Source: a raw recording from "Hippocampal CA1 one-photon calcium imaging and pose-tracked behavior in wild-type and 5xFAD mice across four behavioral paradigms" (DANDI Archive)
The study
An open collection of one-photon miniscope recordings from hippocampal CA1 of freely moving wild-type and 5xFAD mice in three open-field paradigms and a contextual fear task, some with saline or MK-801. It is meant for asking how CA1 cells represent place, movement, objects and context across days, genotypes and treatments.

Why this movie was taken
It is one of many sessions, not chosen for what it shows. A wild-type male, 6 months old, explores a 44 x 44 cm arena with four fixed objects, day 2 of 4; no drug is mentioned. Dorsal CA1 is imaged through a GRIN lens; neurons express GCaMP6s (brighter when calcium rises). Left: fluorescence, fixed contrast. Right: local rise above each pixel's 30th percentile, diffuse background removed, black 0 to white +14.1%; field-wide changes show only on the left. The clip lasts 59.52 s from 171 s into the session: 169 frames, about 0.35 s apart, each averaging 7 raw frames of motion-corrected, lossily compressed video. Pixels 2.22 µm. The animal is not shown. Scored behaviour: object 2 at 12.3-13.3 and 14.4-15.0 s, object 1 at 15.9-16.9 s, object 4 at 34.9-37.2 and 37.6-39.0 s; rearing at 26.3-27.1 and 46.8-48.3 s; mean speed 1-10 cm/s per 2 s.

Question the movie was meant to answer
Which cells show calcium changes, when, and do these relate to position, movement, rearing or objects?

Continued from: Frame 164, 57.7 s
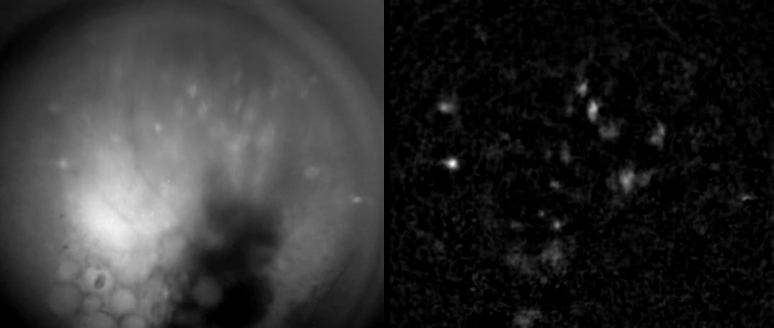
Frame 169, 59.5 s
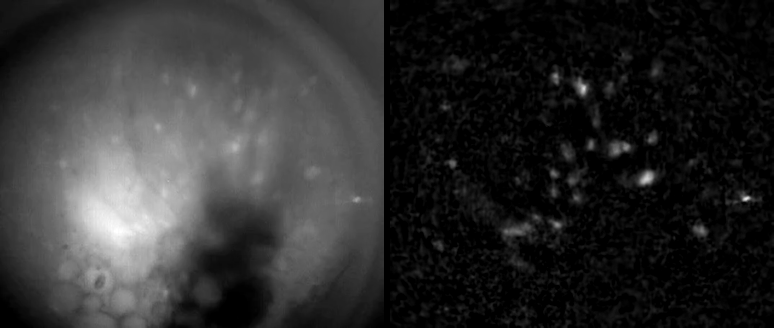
CA1 ends the minute as it began, replacing one small active set with another, now as the mouse speeds up to about 7 cm/s. Above the dark patch, one cell that lit up at 56.0 s finishes fading after 58.1 s, while a neighbour about 50 µm away stays faint until 59.2 s and brightens sharply at 59.5 s, probably through a fresh burst under separate drive. A cell above this pair rises from 58.5 s, several weaker somata left of it join from 58.8 s, and the right-edge cell strengthens. In the upper centre, one cell peaks at 58.5 s as its elongated neighbour fades to a thin trace, perhaps a dendrite.

The left-hand cell declines over about a second from 58.1 s, as after a short burst. The streaks in the bright lower-left tissue are too diffuse to count as somata.

No scored object visit or rearing coincides. Over this minute, activity was sparse and changing, with no convincing lock to objects or rearing, but more sites were active and the whole field was brighter when the mouse ran faster. Place coding remains untested without the track.

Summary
CA1 pyramidal cells fire when combined excitatory drive overcomes inhibition. Bursts admit calcium, and GCaMP6s reports them with a decay of about a second. Over this minute CA1 kept a small active set and repeatedly changed its members. Many cells rose close together at 2.5-3.5, 5.0-5.7, 23.0-23.7 and 39.7-40.4 s, but in numbers that independently timed cells could nearly reach; elsewhere recruitment was mostly stepwise. A pair beside the dark patch fired at 10.6-12.4 s and the same pair again near 15 s. Cells on the patch's right border followed at 18.8-20.5 s, then cells left of and above it by 22.0 s. Activity was lowest at 50-55 s, when the mouse was nearly still, and returned above the patch from 55 s. Neighbours more than about 30 µm apart rose and fell almost independently, so they probably receive largely different drive. Tissue movement stayed within about 2.3 µm, and the large lower bodies never blurred noticeably; their glow mainly follows the brightness of the surrounding tissue, so focus shifts explain little. Small movements do break up some steadily bright spots, as at 37.9 s.

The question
Partly. The movie shows which sites change and when. The clearest behavioural link is speed: field brightness and the number of active sites both rise with it in 2 s bins (rank correlations 0.75 and 0.64), with about twice as many sites active at 7 cm/s or more as at 2 cm/s or less. No other time alignment of the speed record fitted better, slow drift and image movement do not explain it, and the brightness relation holds in another day's recording of this mouse (0.78) and in another mouse (0.87). General excitation, neuropil and more places visited could all contribute. No site locks convincingly to objects or rearing. The border pair fired near object 2 twice, but first began 1.7 s before contact. A blurred upper left patch came on with one visit to object 2 and one to object 4, but also at 56.0 s with no object. The far lower-left cell was active in both rearings, but was at full strength before the first and fired in corners without rearing. Position needs the track.

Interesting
1. Running appears to raise CA1 activity as a whole, not only in particular cells. I am fairly confident of the correlation in these minutes, less of its cause. Test it over whole sessions with frame-by-frame speed, removing neuropil from each cell's trace, and with a calcium-independent fluorophore as a movement control.

2. A site above the dark patch is active repeatedly, at about 3-6, 10, 22-24, 36-40, 56 and 59.5 s, always within about 10 µm. The far lower-left cell has at least seven events, several as the mouse enters a corner. Either could be revisiting a place field, or simply be very excitable; two close cells could share the first site. Extract their traces and map events onto the track over all four days, against time-shuffled controls.

3. One elongated cell carries a thin process in the same direction at 21.3-22.0, 27.6 and 45.7 s, and the process stays dark when its neighbour fires at 23.7 s. This is probably a dendrite filling with calcium during bursts. Confidence is moderate, since the lens distorts. Test whether soma and process signals stay together after source separation, or use two-photon imaging with sparse labelling.

4. The right-edge spot is bright for most of the minute but falls to about a fifth of its peak by 50-55 s, changing slowly with overall brightness. It is present on day 4 too. It may be a cell with high tonic firing, possibly an interneuron, since the CAG promoter is not restricted to pyramidal cells; confidence is low. Check its trace against speed and identify it histologically.

